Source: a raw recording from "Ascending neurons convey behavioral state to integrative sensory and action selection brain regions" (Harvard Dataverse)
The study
The authors screen ascending neurons, which project from the fly's ventral nerve cord to the brain, by imaging their axons in the neck connective while tethered adult female Drosophila behave on a spherical treadmill, spontaneously or after CO2 puffs.

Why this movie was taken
It is one representative recording per driver line, here SS29893 split-Gal4 driving OpGCaMP6f (cyan, calcium) and tdTomato (red, activity-independent); both bright looks whitish. Top: side camera, fly facing right, scale unknown. Bottom: simultaneous two-photon cross-section of the connective, about 0.17 µm/pixel horizontally, vertical scale unknown. White outlines and magenta numbers 0-3 are burned-in axon ROI marks and can hide part of an axon. 300 frames at 30 frames/s, 0-9.97 s; the two-photon image updates only about 4.3 times/s and is held in between. A CO2 puff comes from a needle in front of the fly at 3.0-3.5 s (±0.2 s). This is a shrunken, compressed excerpt (seconds 17-27 of a 150 s composite), picked automatically from the authors' fluorescence traces. The two-photon panel is noisy and not dF/F, so no visible change does not mean no activity. Black or warped margins are probably padding or motion correction. The fastest leg steps are barely resolved.

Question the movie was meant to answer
How, if at all, does calcium in these axons relate to what the fly is doing or to the puff?

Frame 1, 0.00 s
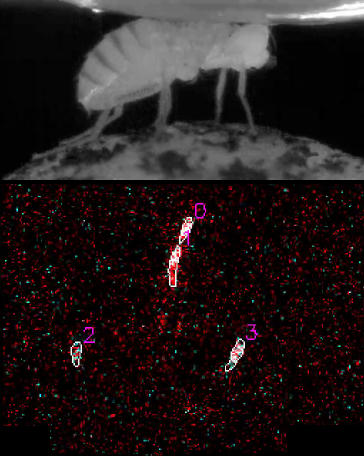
Ascending neurons keep the fly's brain informed about its body. Their cell bodies lie in the ventral nerve cord, where they can pick up leg sensory and motor-circuit signals, and their axons run through the neck connective to the brain. Here those axons are cut in cross-section while the fly is free to move its legs on the ball. Spikes open voltage-gated calcium channels, and OpGCaMP6f brightens as calcium enters; tdTomato marks the same axons regardless of activity, so a rise in GCaMP relative to tdTomato is the useful sign. In the wider study, many ascending neurons reported whole behaviours such as walking, and fewer reported grooming, resting or puffs. The coming CO2 puff will test whether these axons follow the stimulus, the movement it provokes, or neither.

For now the fly appears to stand, its visible legs extended to the ball and the hind legs stretched back, though one frame cannot exclude a slow step. Axons 0 and 1 lie end to end near the middle and are mostly tdTomato-rich, with whitish parts suggesting some GCaMP signal. Axons 2 and 3 sit on opposite sides, probably a left-right pair; 3 looks brighter than 2. The outlines obscure these small profiles, so this is only a provisional baseline.

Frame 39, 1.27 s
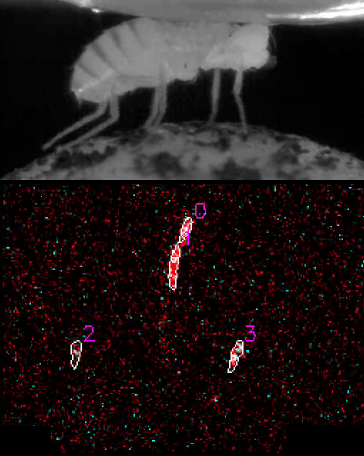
The fly rocks the ball back and forth before any puff, so the earlier impression of standing was wrong. From 0.00 to 1.00 s the ball's markings swing toward the head and then toward the tail about every 0.27 s, each swing carrying them roughly 0.2-0.3 body lengths, with almost no net travel. The middle and front feet largely ride with the ball while the legs fold and extend, and a hind leg repeatedly lifts clear, most plainly at 0.37 s. Leg muscles are probably pushing and pulling on nearly fixed footholds instead of stepping. The fly then pauses from about 1.03 to 1.20 s, and a tailward stroke begins at 1.23 s. Leg motor circuits and proprioceptors must be strongly engaged, giving these axons movement signals they could carry.

No axon shows a sustained rise in GCaMP relative to tdTomato. Axons 0 and 1 stay largely tdTomato-rich. Axon 2 briefly looks more GCaMP-rich around 0.4-0.7 s, and axon 3 varies too, but both changes are within flicker. Vigorous leg work and ball movement alone therefore have no clear calcium correlate here so far, though weak or brief activity could be missed.

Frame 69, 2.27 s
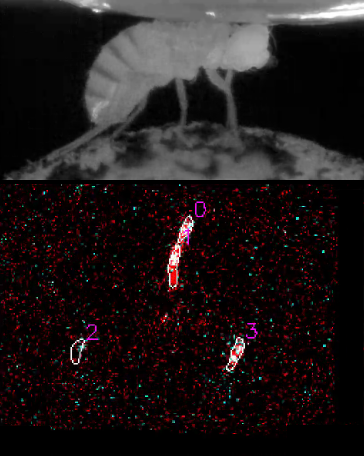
The fly makes one long push and pull on the ball, then shifts its posture, still before any puff. Through about 1.50 s the ball's markings travel tailward by nearly half a body length, and from 1.53 to 1.63 s they are brought back almost as far as a hind leg swings clear of the ball. After that the ball only creeps, mostly tailward, although the legs keep moving: a hind leg lifts again near abdomen height between 1.90 and 2.07 s, by 2.10 s a middle leg is swept back beside the hind legs, and the front legs then cross. By 2.27 s the abdomen curls sharply down toward the ball, probably through ventral muscle contraction. This is a mixture of strokes and a whole-body posture change, with no sustained walking.

Axon 0 and the upper part of axon 1 look slightly more GCaMP-rich from about 1.9 s, within or barely beyond earlier flicker. Axon 2 looks more GCaMP-rich in one update at 1.83 s and then loses it; by 2.07 s its profile has also shifted within its outline, so tissue displacement contributes. Axon 3 shows no clear change.

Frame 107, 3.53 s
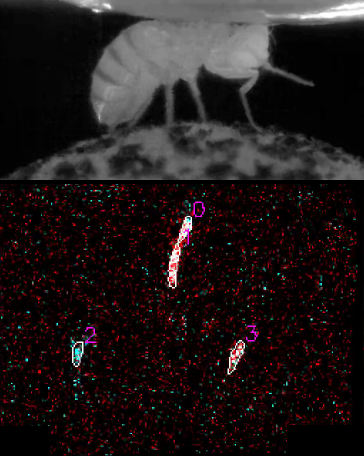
The fly first holds an almost still posture, then breaks into vigorous leg movement around puff onset. From 2.27 to 2.97 s it keeps its abdomen curled, with the tip near or against the ball; a foreleg lifts and reaches at 2.77-2.80 s, but the ball hardly turns. By 3.03 s the front legs are thrown forward and the ball jerks tailward, then is pulled back headward until about 3.20 s. From about 3.25 s the markings travel tailward without reversing, so forward walking has begun within the puff, and by 3.53 s a foreleg is held out ahead of the head. Sensory detection of CO2 or airflow probably recruited leg motor circuits, but puff timing is uncertain and the fly also moved spontaneously earlier.

Axon 2 becomes more GCaMP-rich, slightly from about 3.0 s and clearly by 3.47 s, while its tdTomato stays steady. Axons 0 and 1 also whiten from about 2.8-3.0 s with tdTomato little changed. This could be a modest calcium rise, although outline overlap and tissue displacement near 3.10 s weaken that reading. Axon 3 shows no matching rise, so a shared response by the presumed pair is not supported. Puff and movement now coincide, so no calcium change can yet be assigned to either.

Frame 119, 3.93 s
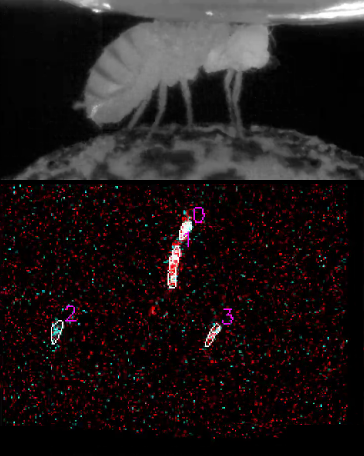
The fly is now walking forward, the clearest sustained bout so far. Apart from a slowing near 3.57-3.60 s, the ball's markings travel tailward until a hesitation at 3.90 s, while a foreleg is raised beside the head at 3.60 s, both front legs return to the ball, and a foreleg reaches out again at 3.80 s. The legs probably alternate rearward power strokes with forward swings under rhythmic motor circuits in the ventral nerve cord. The abdomen tip also lifts slightly from the ball. CO2 or airflow could have triggered this bout, but spontaneous walking remains possible.

Axon 0 and the upper part of axon 1 look whiter than before the puff in both new two-photon updates, consistent with modestly more GCaMP signal while walking starts; axon 1 keeps tdTomato-rich stretches. Axon 2 stays GCaMP-rich at 3.70 s, then is weaker at 3.93 s, when axons 2 and 3 shift together while 0 and 1 barely move. That suggests the connective is deforming, so the weakening need not mean falling calcium. Axon 3 shows no clear rise.

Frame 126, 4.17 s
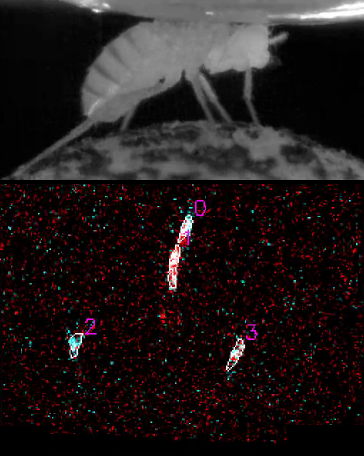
The fly drives a strong forward stride after a brief pause, so the walking bout is less continuous than I described. From 3.93 to 4.00 s the ball barely turns while one foreleg lifts and extends ahead of the head. That leg is down by 4.03 s, a foreleg reaches out again at 4.07 s and is planted well forward by 4.10 s, and a hind leg stretches far back behind the abdomen. The ball turns quickly, its markings moving tailward, and a foreleg is raised again at 4.17 s. Hind-leg extensors and foreleg retractors are probably supplying propulsion.

The one new two-photon update at 4.17 s shows axon 2 compact and GCaMP-rich again, so its weakening at 3.93 s was no lasting calcium drop. Axons 0 and 1 are at their whitest so far, with GCaMP spreading around the upper end of axon 0 and less tdTomato-only area, which strengthens a modest calcium rise around the start of walking. Axons 2 and 3 shift together once more while 0 and 1 stay nearly fixed, supporting deformation of the connective during movement. Axon 3 shows no clear rise. At about 4 updates/s, calcium cannot be matched to individual steps.

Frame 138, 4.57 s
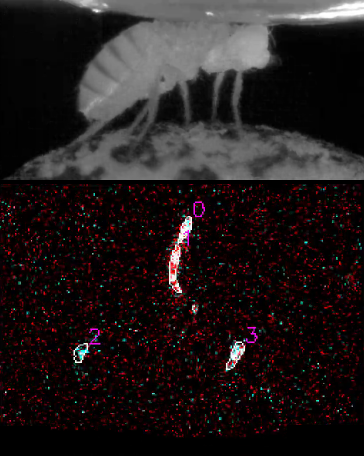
The fly hesitates once more, then strides forward with brief stalls. Around 4.20-4.27 s the ball slows and even rocks slightly headward as a foreleg is lowered and held out again. At 4.30 s a foreleg is planted well ahead, the stretched hind leg has been drawn in, and the ball jumps tailward; it stalls at 4.33 s as the other foreleg rises, then its markings run tailward from 4.37 s. The legs reposition between samples through 4.57 s. Ventral nerve cord circuits are probably still alternating swing and power strokes, about a second after the puff, so walking outlasts the stimulus.

The only new two-photon update, at 4.40 s, shows the upper part of axon 3 more GCaMP-rich. This is its first hint of a rise and, with axon 2 still GCaMP-rich, weakly reopens a shared pair response to walking. Axons 0 and 1 remain whiter than before the puff but do not increase further. Axon 2 shifts more than axon 3, and axon 1's lower end gains a hook with a small separate profile beyond it, so the imaged section may have moved.

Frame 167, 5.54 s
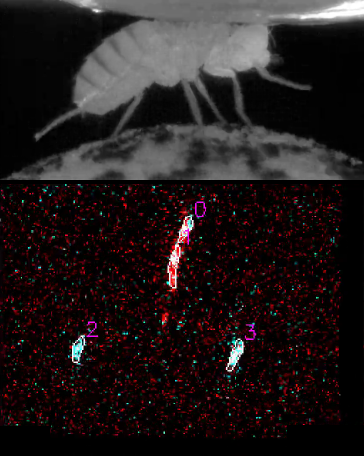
The fly keeps striding about two seconds after the puff, so the leg rhythm no longer depends on the stimulus. Forelegs lift in quick succession, at about 4.80, 4.87, 4.97 and 5.05 s, with a foot planted between lifts; if the two alternate, each cycles roughly six times per second. By 5.20 s the forelegs are down and the hind legs drawn forward. A hind leg stretches back and lifts clear behind the abdomen at 4.80, 5.00 and again by 5.54 s, when a foreleg reaches out again. The ball's markings travel mostly tailward.

Axons 2 and 3 now both look GCaMP-rich. The rise in 3 persists through several two-photon updates, and its lower end, tdTomato-rich at 4.57 s, is whitish by 5.37 s. This strengthens a shared calcium rise in the presumed pair during walking. Its persistence makes a brief puff response less likely, though a lasting puff-induced arousal remains possible.

The whitening of axons 0 and 1 subsides toward its pre-puff level although walking continues, so any rise there was tied more to the onset than to walking itself. The connective deforms near 4.90 s, shortening axons 0 and 1 and lengthening 3, then largely recovers by 5.20 s, so motion alone poorly explains the later brightness of 2 and 3.

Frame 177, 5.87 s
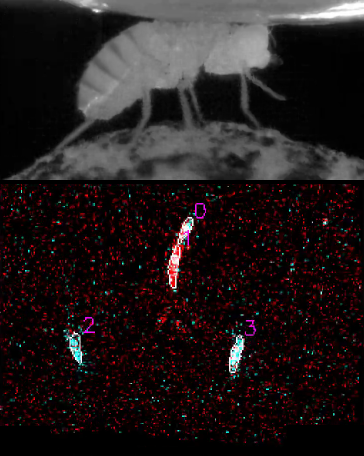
The fly keeps walking forward, with one leg cycle following another too fast for the calcium imaging to follow. The foreleg held out at 5.54 s is planted well ahead by 5.60 s, and the trailing hind leg is drawn in. A hind leg is again lifted behind the abdomen at 5.77 s, one is back under the body by 5.87 s, and a foreleg reaches out once more. The ball's markings move tailward fast until about 5.60 s, nearly stop at 5.70-5.73 s while the feet hold their places, then speed up again as stance legs probably push rearward.

Axons 2 and 3 stay GCaMP-rich through both new two-photon updates, supporting a signal sustained during walking. It could encode the walking state, or be step-locked activity blurred by GCaMP kinetics and sparse sampling. In the second update axon 2 changes tilt, GCaMP spreads past its outline, and the small tdTomato profile beyond axon 1 becomes diffuse, so the connective probably deformed again. Axon 1 stays tdTomato-rich, and axon 0 keeps only its small GCaMP-rich spot.

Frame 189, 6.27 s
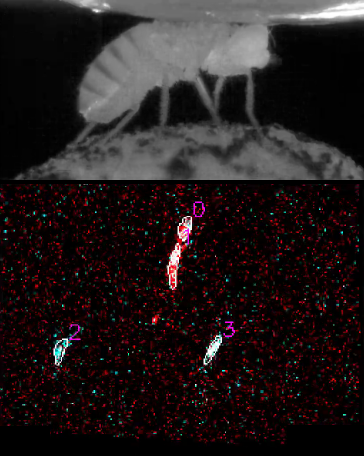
The fly keeps walking forward, and its forelegs now swing forward in quick succession. A foreleg is planted well ahead at 5.94 s, one is lifted level with the head at 6.00 s and down by 6.03 s, and further lifts follow at 6.07, 6.14 and 6.20 s, before both front legs are down at 6.27 s. The two forelegs are probably alternating, though this side view cannot reliably tell them apart; if so, each cycles about six to seven times per second. A middle leg also lifts off at 6.14 s. The ball's markings move tailward throughout, slowing a little at 5.94 s and fastest at about 6.00 s.

Axons 2 and 3 remain GCaMP-rich in the first new two-photon update, extending the walking-associated signal. In the second, both look smaller and shift in the same direction while axons 0 and 1 stay nearly fixed, so deformation could explain the reduced area without falling calcium. Axon 1 stays tdTomato-rich. Axon 0's small GCaMP-rich spot is gone by 6.27 s, so it does not support sustained walking activity there.

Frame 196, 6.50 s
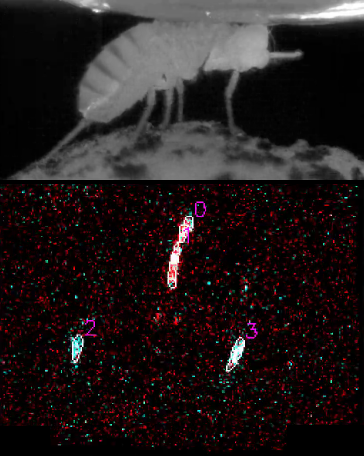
The fly keeps stepping, with a clear foreleg rhythm but a brief loss of propulsion. A foreleg is held out ahead of the head at 6.30, 6.40 and 6.50 s, with one lowering at 6.34 s and one planted well forward at 6.44 s. If the two forelegs alternate, each cycles in roughly 0.2 s, about 5 steps per second and slower than just before. One hind leg is drawn in while the other trails. The ball's markings move tailward until about 6.40 s and then nearly stop until 6.50 s, although the legs keep repositioning, so swing movements continue for a moment without stance legs driving the ball.

Axons 2 and 3 remain GCaMP-rich in the single new two-photon update, at 6.50 s. Axon 3 regains area, so its smaller size at 6.27 s did not mark a lasting calcium drop. Both again shift together while 0 and 1 barely move, and the small tdTomato profile beyond axon 1 turns diffuse, supporting continued deformation. Slight GCaMP signal at the top of axon 0 and whitening in axon 1 are within flicker. One update per step or so cannot separate a walking-state signal from blurred step-locked activity.

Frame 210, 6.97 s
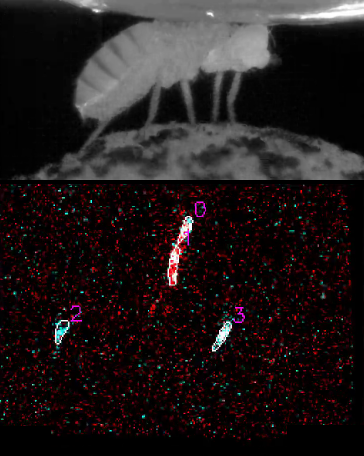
The fly keeps walking but its rhythm slackens and hesitates. A foreleg is out ahead of the head at 6.50 s and planted by 6.57 s; further reaches follow at 6.60-6.64, 6.74 and 6.87-6.90 s, so successive lifts drift from 0.10 to about 0.13 s apart. Between 6.67 and 6.74 s the standing feet and ball hardly move, then the ball's markings travel tailward again as a middle leg lifts and swings forward at 6.80-6.90 s. By 6.97 s the forelegs are down, almost vertical. Motor circuits are probably varying step timing from stride to stride, possibly with load feedback from the legs.

Axons 2 and 3 stay GCaMP-rich in both new two-photon updates, despite this brief hesitation. That fits a walking-state signal, although slow GCaMP decay would also bridge so short a pause. At 6.97 s both shift together toward axons 0 and 1, and GCaMP spills below axon 2's outline, so its apparent shape reflects connective deformation. Axon 1 stays tdTomato-rich; axon 0's whitening is within flicker.

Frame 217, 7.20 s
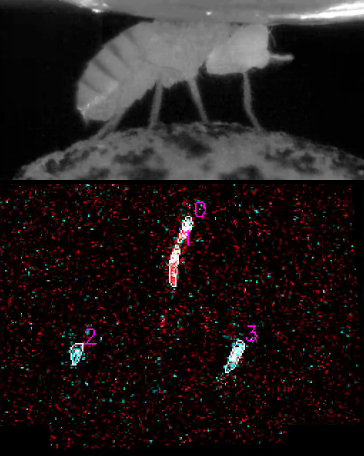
The fly regains a quick stepping rhythm after its brief hesitation. A foreleg is raised ahead of the head at 7.00 s and planted by 7.04 s, while the other slants so far back that its foot meets a middle leg's. Both are nearly together by 7.07 s, one is well ahead by 7.14 s, and another lift appears at 7.20 s. Alternating forelegs would again give about 5 steps per second. The trailing hind leg is drawn in by 7.07 s. From 7.14 to 7.20 s the leading foot and ball markings travel tailward together, which shows the stance leg carrying the ball backward, probably through foreleg retractors.

Axons 2 and 3 remain GCaMP-rich in the one new two-photon update, at 7.20 s, so their walking-associated signal persists. They reverse their 6.97 s shift, moving away from the nearly fixed axons 0 and 1, and axon 2 is shorter. Connective deformation explains this better than falling calcium. Axon 1 stays tdTomato-rich; axon 0 shows no clear rise.

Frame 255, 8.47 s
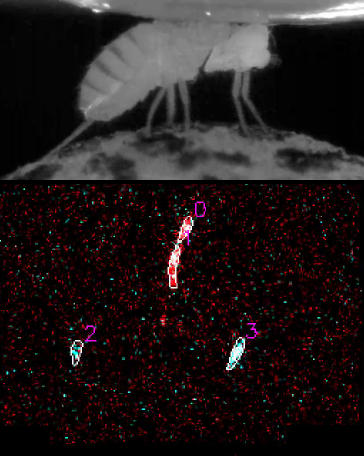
The fly ends its forward walk, steps backward, and comes nearly to rest. The ball pauses at about 7.30-7.40 s, then its markings run fast tailward until about 7.70 s, with one foreleg slanted back until its foot nearly meets a middle leg's at 7.64 s. From 7.73 to 7.90 s the ball barely moves. It then reverses: from 7.93 to 8.25 s the markings travel toward the head by roughly one body length while forelegs, middle legs and a hind leg reposition, a short bout of backward walking. Headward rotation of the ball is the signature of backward walking in other treadmill work (PMC6197219). After a small forward correction the ball stops by about 8.43 s, so rhythmic propulsion has probably ceased.

Axon 3 stays GCaMP-rich apart from a dip at 7.67 s. Axon 2 is fainter at 8.04 s, recovers at 8.27 s and is fainter again at 8.47 s; it also shifts at 7.84 s, so deformation may contribute. Neither axon drops during the reversal, so the signal need not require forward walking, but the bout lasts barely one or two updates and GCaMP decay would bridge it. Axon 1 stays tdTomato-rich; axon 0 looks whitish until 8.27 s and tdTomato-rich at 8.47 s, only a tentative change.

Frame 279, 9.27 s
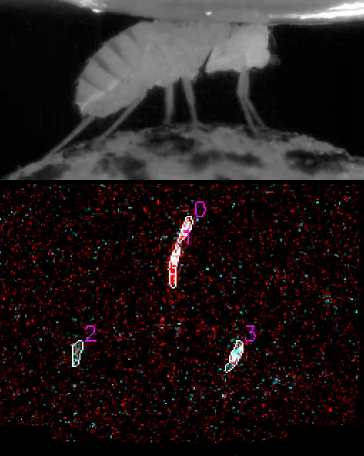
The fly has stopped walking and settled into a stance, so the slowing seen at 8.47 s was the end of the bout, or at least a longer pause. A hind leg moves back beside its trailing partner between 8.60 and 8.74 s; after that the legs hardly move. The ball shifts only slightly, toward the head rather than tailward, as the forefeet draw closer and the abdomen tip lifts a little. This is probably a postural adjustment, with rhythmic leg drive switched off.

Axon 3 stays GCaMP-rich at 8.60 s, then has a smaller GCaMP-rich area with more tdTomato by 9.14 s. Axon 2 is faint, with some tdTomato visible at 9.14 s. Tissue deformation may contribute, but a fall in both after stepping ends strengthens the link to walking. The delay in axon 3 fits slow calcium clearance and GCaMP decay, or firing that outlasts propulsion. Axon 0 whitens again, so its change at 8.47 s was probably flicker; axon 1's lower end stays tdTomato-rich.

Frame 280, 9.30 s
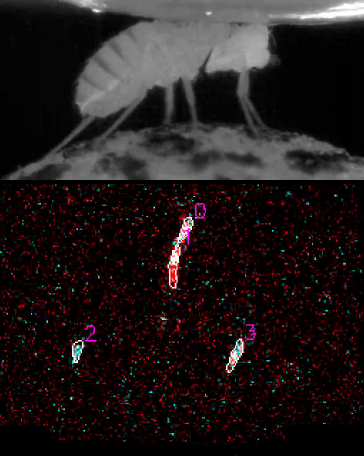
The fly holds the stance it had at 9.27 s: its legs, abdomen and ball do not visibly move in this 0.03 s. The interval therefore adds no new behaviour, only one two-photon update taken during quiet standing.

In that update axon 3 is narrower and its GCaMP-rich core is smaller, with whitish signal and tdTomato speckle along its length. This is compatible with calcium continuing to clear after walking, but a slimmer profile could also come from a slight change in the imaged section. Axon 2 is shorter yet looks slightly more GCaMP-rich than at 9.27 s, so the pair does not fall together here and the link between its decline and the end of stepping is weaker than I suggested. Both changes are within earlier flicker. Axon 1's lower end stays tdTomato-rich, and axon 0 shows no clear change.

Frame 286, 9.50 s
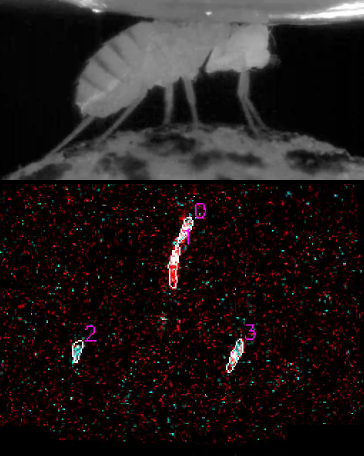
The fly keeps standing quietly: its feet, abdomen and ball stay in place from 9.30 to 9.50 s, apart from a barely detectable shift in a middle leg. With the legs nearly still since about 8.74 s, this stop far outlasts the brief hesitations within the walking bout, which supports a real end to walking. Standing still needs muscle force, so slow leg motor neurons are probably firing tonically, with load and joint-angle feedback holding the stance while the stepping rhythm is off.

The two-photon image is the same held update already seen at 9.30 s, so it says nothing new about calcium. Whether GCaMP in axon 3 keeps falling during rest, and whether axon 2's slight recovery is real, remains open until the next update.

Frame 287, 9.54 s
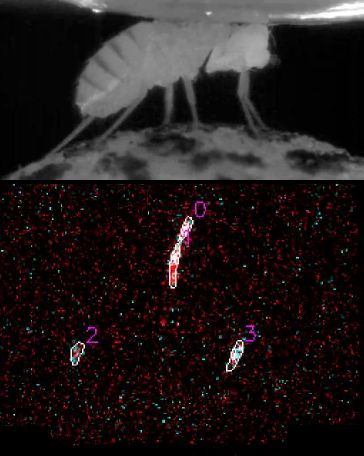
The fly is still standing, with legs, abdomen and ball unchanged over this 0.03 s, so the only new evidence is one two-photon update about 0.8 s into near-stillness.

Axon 2 now has less GCaMP and more tdTomato inside its outline, so its slight recovery at 9.30 s did not last. Its position and size barely change and tdTomato does not fade, which makes movement out of the section a poor explanation. Lower calcium at rest than during walking is more likely, although one noisy update cannot establish it. Axon 3 still has a compact GCaMP-rich core and does not fall further. The presumed pair therefore again differs: axon 3 may clear calcium more slowly, keep firing at a low rate during standing, or have a higher resting GCaMP signal. Axon 1's lower end remains tdTomato-rich, and axon 0 shows no change beyond flicker.

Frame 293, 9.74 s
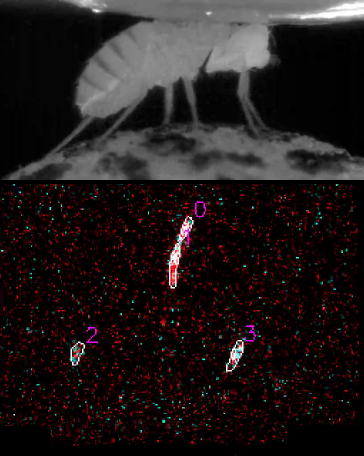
The fly keeps standing: its feet, abdomen and the ball's markings stay in place from 9.54 to 9.74 s, which extends near-stillness to about one second. No leg shows the start of a new swing, so the drive for stepping probably remains suppressed while tonic muscle force holds the stance.

The two-photon image is the same held update already seen at 9.54 s, so neither axon 2's lower GCaMP nor axon 3's remaining GCaMP-rich core has been tested again. Waiting longer at rest would help, because GCaMP6f usually decays within about a second in other neurons. If axon 3 stays GCaMP-rich in the next update, slow indicator decay becomes a weaker explanation, and continued low-rate firing or a higher resting signal becomes more likely.

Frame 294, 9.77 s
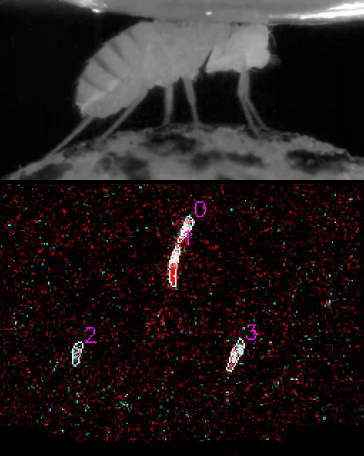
The fly is still standing, with legs, abdomen and ball unchanged, so this interval's evidence is the new two-photon update about one second after the legs became nearly still.

Axon 3 keeps a small GCaMP-rich core in its upper half, with whitish signal and tdTomato speckle below, but its GCaMP signal relative to tdTomato is the lowest since walking was under way and lies only a little above its pre-puff level. Across the updates since 8.60 s it has fallen gradually, while tdTomato stayed steady. Slow calcium clearance and GCaMP6f decay over about a second can therefore account for most of what remains, and continued firing during standing is possible but not needed. The panel is not dF/F and one update is noisy, so a slightly higher resting calcium in this axon cannot be excluded.

Axon 2 stays small and dim, with mixed GCaMP and tdTomato. It shows slightly less tdTomato than at 9.54 s, so the drop reported then is neither extended nor firmly confirmed. Axon 1's lower end remains tdTomato-rich, and axon 0 changes only within flicker.

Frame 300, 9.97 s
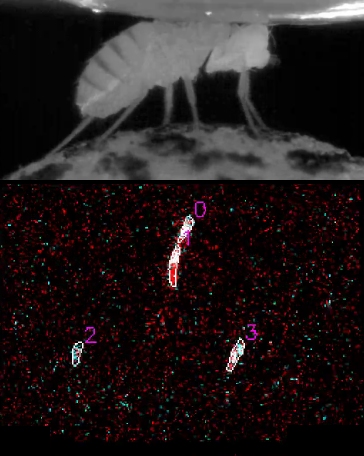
The fly ends the recording standing quietly: its legs, abdomen and the ball do not visibly move from 9.77 to 9.97 s, about 1.2 s after stepping stopped. Tonic leg muscle force probably still holds the stance, with no sign of a new step.

The two-photon image is the held update from 9.77 s, so it cannot show whether calcium in axon 3 falls further or axon 2 stays dim.

Over the whole excerpt, axons 2 and 3 were most GCaMP-rich during forward walking, long after the puff, and fell back toward their pre-puff level in the final stand. Rocking the ball back and forth early on brought no such rise. This favours a signal related to sustained walking over a brief puff response or a report of any leg movement, but only tentatively: there was one puff and one long walking bout, and the connective deformed during movement. Axons 0 and 1 whitened modestly around puff and walking onset, then largely relaxed while walking continued; outlines, noise and tissue displacement keep that change uncertain.

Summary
Ascending neurons carry information from the ventral nerve cord to the brain. GCaMP in their axons reports calcium entering with spikes, and tdTomato marks the same axons regardless of activity. The fly rocked the ball back and forth without net travel for the first second, made one longer push and pull until about 1.6 s, curled its abdomen at 2.27 s and held nearly still until about 2.97 s. Its legs moved again around puff onset, and forward walking ran from about 3.25 to 7.7 s with brief stalls, at roughly two body lengths per second, probably driven by rhythmic leg circuits in the nerve cord. A short backward walk of about one body length followed at 7.93-8.25 s. The legs were nearly still from about 8.8 s to the end.

Axon 2 became clearly GCaMP-rich at about 3.5 s and axon 3 from about 4.4 s. Both stayed so through most of the walking and fell toward their pre-puff level during the final stand. Axons 0 and 1 stayed largely tdTomato-rich, with a modest whitening at about 3.0-4.4 s that relaxed although walking went on.

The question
The movie answers partly. Calcium in axons 2 and 3 probably relates to walking: GCaMP is richer at 6.50 s, three seconds after the puff, than at 0.00 s or during the stand at 9.30 and 9.97 s. A brief puff response fits this poorly, but lasting puff-induced arousal could contribute. Axon 2's rise near 3.5 s coincides with both puff and movement, and at 4.17 s axon 2 is GCaMP-rich while axon 3 is not. Axons 0 and 1 may respond weakly to the puff or to starting to walk, which coincide. One puff, one long bout, noise, and deformation of the connective prevent a firm conclusion, and sampling at 4.3 updates/s cannot resolve individual steps.

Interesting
1. Axons 2 and 3, presumably a left-right pair, differ in timing: 2 rises about a second earlier and dims about half a second sooner. This could mean side-specific signals, such as turning, or different baselines. Confidence is low, because deformation affects axon 2 more. Test: compare tdTomato-normalised traces with ball rotation over many bouts.

2. Rocking the ball before 1.0 s moved legs and ball vigorously but brought no clear rise in either axon, and neither dropped during the backward walk. The neurons might report a sustained walking state rather than leg or ball movement, regardless of direction. Confidence is low to moderate, because GCaMP could bridge the short reversal. Test: compare rocking, forward, backward and passive leg movement, and try silencing leg proprioceptors.

3. Axons 2 and 3 often shift together while 0 and 1 stay nearly fixed, so the connective deforms unevenly, perhaps under pull from neck muscles or gut movement. I am fairly sure of the displacement but not of its cause. Test: image tdTomato faster and in volumes, alongside leg, neck and abdomen tracking.

